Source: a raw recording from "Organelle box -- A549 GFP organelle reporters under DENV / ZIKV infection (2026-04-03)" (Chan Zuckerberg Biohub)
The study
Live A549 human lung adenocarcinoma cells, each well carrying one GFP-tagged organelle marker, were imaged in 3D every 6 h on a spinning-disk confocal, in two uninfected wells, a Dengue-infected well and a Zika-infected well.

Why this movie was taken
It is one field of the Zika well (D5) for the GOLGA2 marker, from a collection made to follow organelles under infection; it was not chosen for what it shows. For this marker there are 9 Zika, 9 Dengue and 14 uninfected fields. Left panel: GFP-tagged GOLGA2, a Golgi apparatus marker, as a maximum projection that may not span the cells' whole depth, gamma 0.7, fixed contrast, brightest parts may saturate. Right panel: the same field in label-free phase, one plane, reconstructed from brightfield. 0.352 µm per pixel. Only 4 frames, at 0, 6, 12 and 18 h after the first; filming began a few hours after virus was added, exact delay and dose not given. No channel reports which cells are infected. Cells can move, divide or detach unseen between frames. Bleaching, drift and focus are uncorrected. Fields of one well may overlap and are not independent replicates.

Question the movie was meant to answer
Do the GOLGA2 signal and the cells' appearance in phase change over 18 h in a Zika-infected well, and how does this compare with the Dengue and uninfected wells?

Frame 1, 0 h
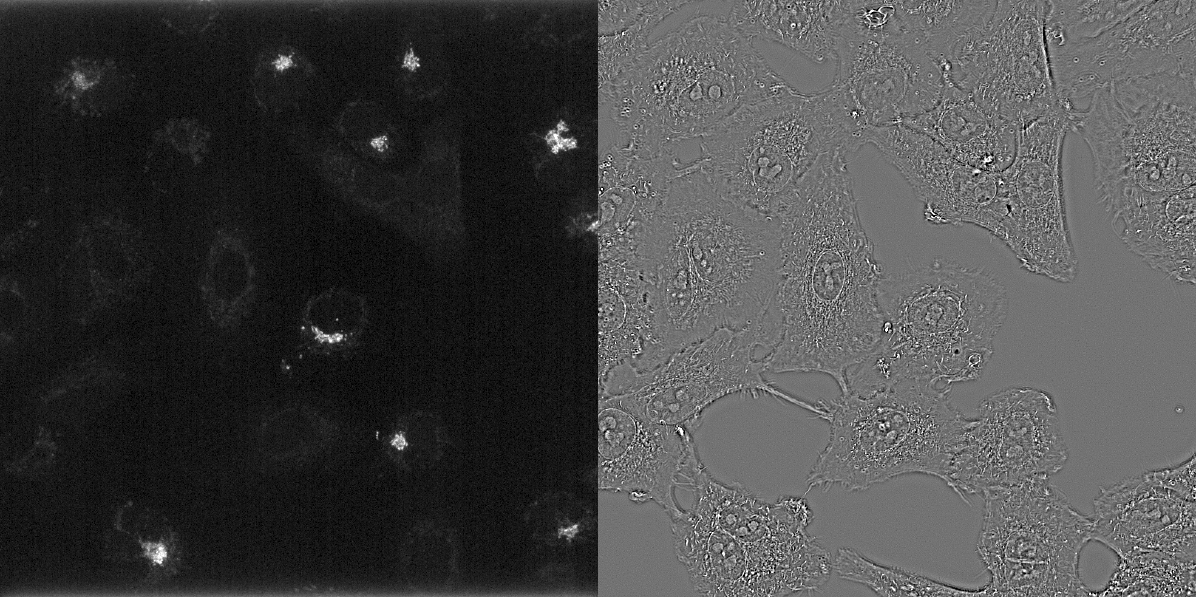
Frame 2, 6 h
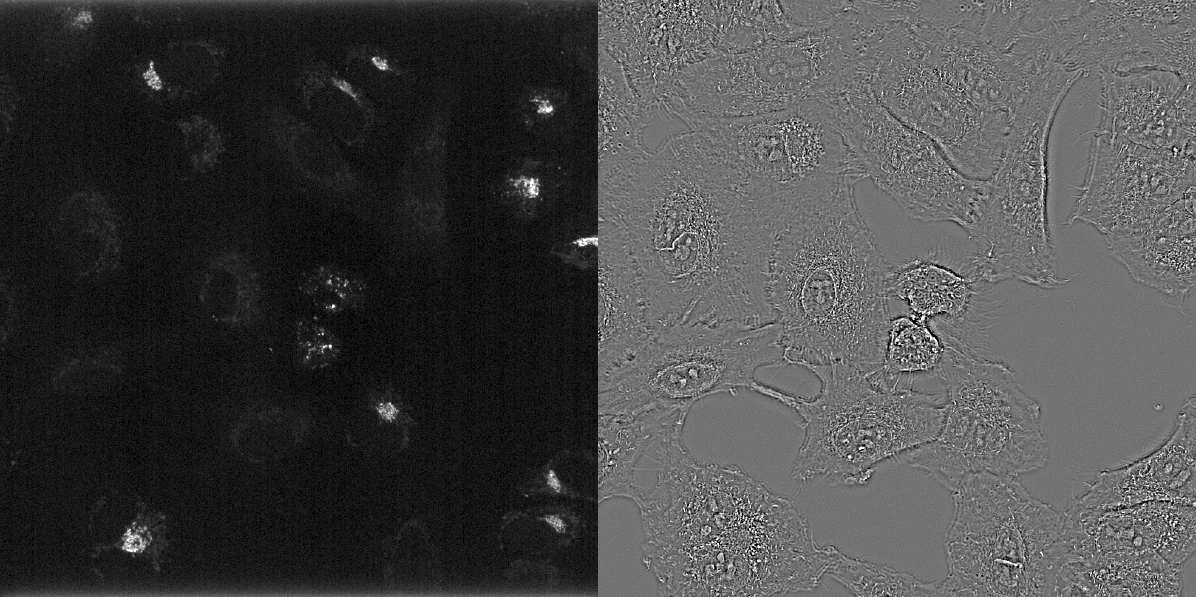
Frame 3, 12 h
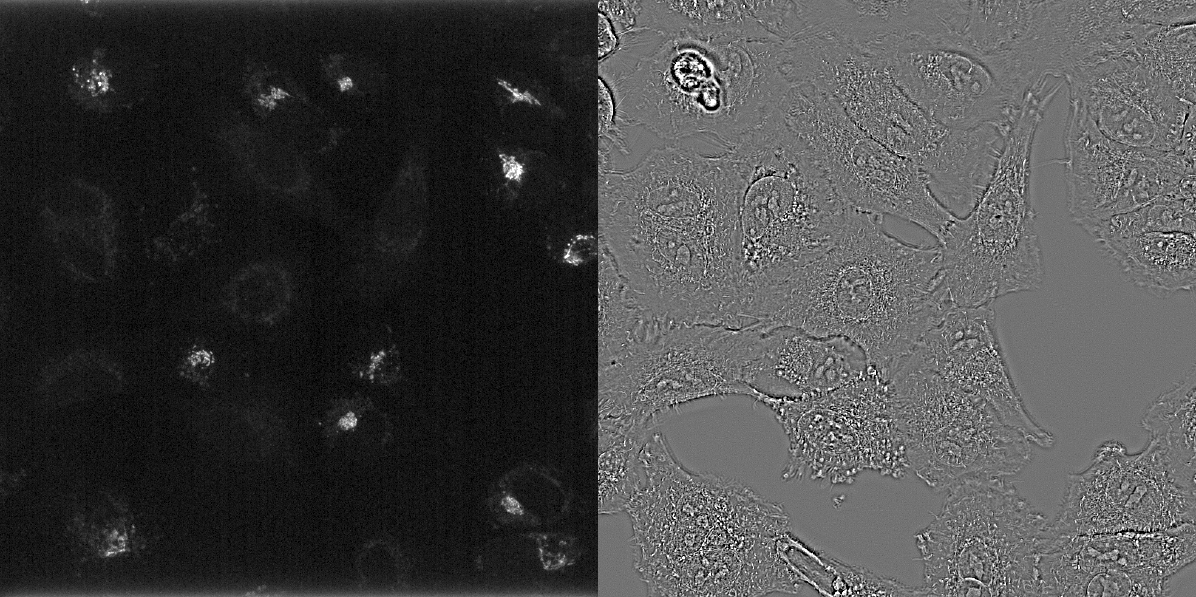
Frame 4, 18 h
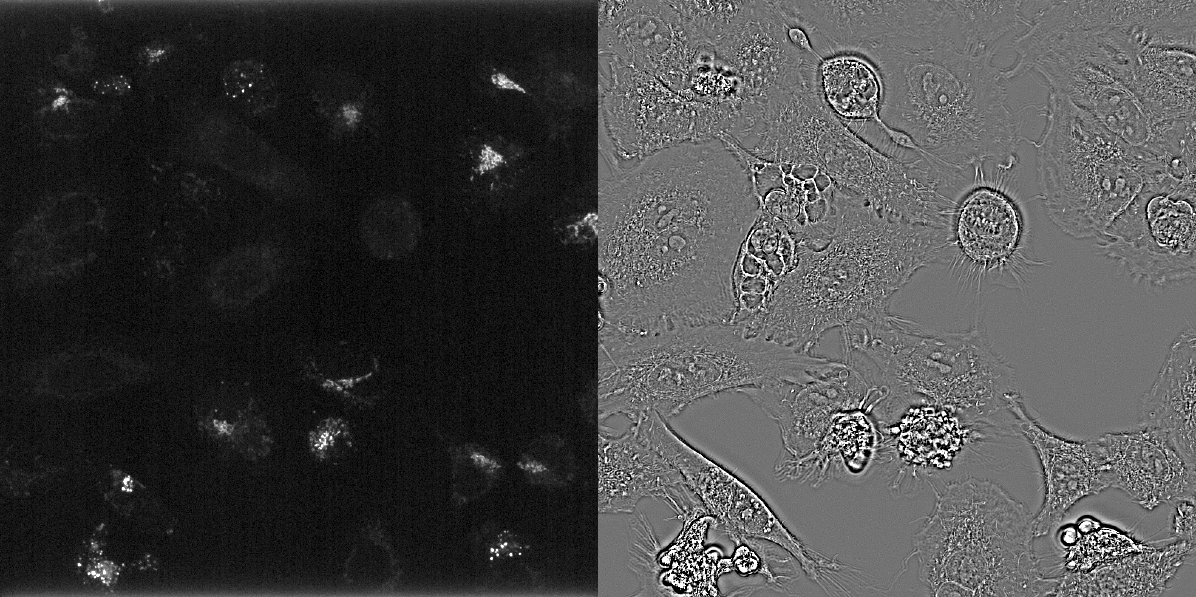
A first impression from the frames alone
One cell appears to loosen its Golgi in steps before it blebs. The frames show one compact bright cluster at 0 h, a cluster with a surrounding halo at 6 h, and a wider, grainy patch at 12 h while the cell there is still flat and attached. At 18 h clumped puncta lie over a shrunken, blebbed cell. If this is one cell, ribbon loosening began at least one interval before visible death. That order does not fit dispersal that only follows late caspase cleavage of golgins. It would fit a slower step such as impaired ER-to-Golgi traffic, loss of tethering or weakened microtubule/dynein gathering, or an early sublethal stage of the death programme. Cell identity across 6 h gaps is inferred, and infection is unmarked.

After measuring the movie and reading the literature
Golgi loosens in flat cells in virus wells
Twelve hours into filming the Golgi was loose in 26 of 42 flat cells in four virus-well fields but in 2 of 33 in two uninfected fields, so the highlighted cell's loosening before it blebbed follows its well, and whether loosening foretells death could not be settled.

What could not be tested comes first: no channel shows infection or caspase activity, there is no z data, and the fate test has too few deaths to exclude a moderate effect.

The lower-left cell does broadly what the first reader described. Its GOLGA2 cluster is compact at 0 h, wider at 6 h, open and grainy at 12 h, and scattered as puncta over a blebbed body at 18 h. Solidity falls 0.67, 0.49, 0.44, 0.23 and hull grows 36 to 125 µm², but the fragment count jumps only at 18 h. The signal halves at 12 h; dimming, noise and blur of the 0 h image do not reproduce the loose shape. A 2D projection could still hide a change in height or captured depth. There are two nuclei with one Golgi between them, and a second cell beside it at 18 h, so identity is likely rather than proved.

The controls change its meaning. At 12 h the Golgi was loose in 13 of 25 flat Zika cells, 13 of 17 Dengue and 2 of 33 uninfected. The contrast appears in all four virus-well fields, at other cut-offs, at matched brightness and in isolated cells. There is one well per virus, and Zika already differs slightly at 0 h, so an early infection effect and a well effect cannot be told apart.

Does loosening lead to death? Automatic links gave 5 of 7 loose among cells about to become refractile and 22 of 31 among those that did not (p=1.0; solidity p=0.28). No link rule or cut-off gave a significant difference, but power was 43% for an AUC of 0.71. By eye, two links were doubtful and two were added; of seven plausible blebbing cells six were loose first and one was compact. So the order recurs, as the first reader proposed, yet looseness is also usual in cells that do not bleb within 6 h (24 of 34). Neither a death-linked step nor independence from death is shown.

The narrow inference stands: loosening occurs in flat cells, which disfavours dispersal only at late caspase cleavage. Impaired traffic, Golgi stress, microtubule change and early caspase-2 are untested.

No paper accompanies the record. GM130 dispersal by both viruses is published for fixed cells at 48 h (PMC8648732), and Golgi disruption before death is reviewed (PMC4635215). What remains new is live timing in A549 and a first, inconclusive fate comparison. Next: all 32 fields, scored blind, with infection and caspase markers at short intervals.

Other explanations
1. Early sublethal step of the death programme (about 15%): for, 6 of 7 by-eye blebbed cells were loose first, and phase at 12 h is coarser in cells about to bleb; against, 24/34 non-refractile cells were loose too and one compact cell apparently blebbed. Those 34 were followed for only 6 h and may die later, so this is not refuted.
2. Dispersal only after late executioner caspase cleavage: disfavoured as the whole story because 26 of 42 flat virus-well cells are loose at 12 h; flatness is not proof of no caspase activity. The last scatter at 18 h may be this.
3. Wrong identity, or an apposed pair of which one dies (about 8%): two nuclei and an extra cell at 18 h speak for it; one shared Golgi, position and retraction fibres against.
4. Projection, focus or dimming (about 7%): signal halves at 12 h; simulated dimming, noise and blur fail to reproduce it and uninfected wells lack it, but cell flattening or a change of captured depth is untested.
5. Well effect, or stress or cytokines from neighbours: not excluded with one well per virus. Zika already differs slightly at 0 h (solidity 0.66 vs 0.72, p=0.007), which fits either early infection or a pre-existing well difference.
6. G2/S ribbon loosening: possible in single cells; cell cycle not measured.

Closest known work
Nearest: PMC8648732 (opened): DENV or ZIKV at 48 hpi changes GM130 (the GOLGA2 product) from compact to dispersed, monensin-like, in Vero, BHK-21 and C6/36 cells; called a Golgi stress response; NS1 expression alone suffices. Same protein, viruses and direction. Differs: fixed cells, one late time, no A549, no per-cell fate. Left as new: live A549 timing (loosening visible by 6-12 h of filming) and a first, inconclusive, fate comparison.
PMC4635215 (opened): review; most evidence puts Golgi disruption before cell death; mainly neuronal, not flavivirus. The order seen here is therefore not new in kind.
PMC8699624 (opened): in ZIKV-infected SNB19 cells at 24 h p.i. GM130 lies at the core of and around the viroplasm; fixed, no fate.
PMC3972681 (opened): Golgi scatters in apoptotic HeLa cells; drug-induced and fixed.
PMC7600424 (opened): live single-cell time-lapse of Golgi dispersal in coxsackievirus infection; same design idea, different virus.

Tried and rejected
Simulated dimming, noise and blur of the 0 h Golgi rejected as the cause. Crowding rejected as the cause: solidity does not depend on spacing in Zika (rho -0.06, p=0.56) or Dengue (0.15, p=0.26) and only weakly in uninfected fields (-0.19, p=0.04). Radius of gyration discriminates poorly (0 h p=0.89, 12 h p=0.015). Fate at 0->6 and 6->12 h gave no refractile outcome among linked cells, so is uninformative. Fate test repeated over three link distances, two 12 h filters and three refractility cut-offs: no significant result; with the strict 12 h filter only 0-4 dead cells remain. Phase granularity at 12 h separated cells refractile at 18 h (AUC 0.89), but this is post hoc, n=7, includes cells already slightly refractile and uses at least one doubtful link. The flat filter leaves few virus-well cells at 18 h (Zika 10, Dengue 10), so 18 h is not used for the main claim. My earlier wording that dying cells were "no looser" was too strong and is withdrawn.

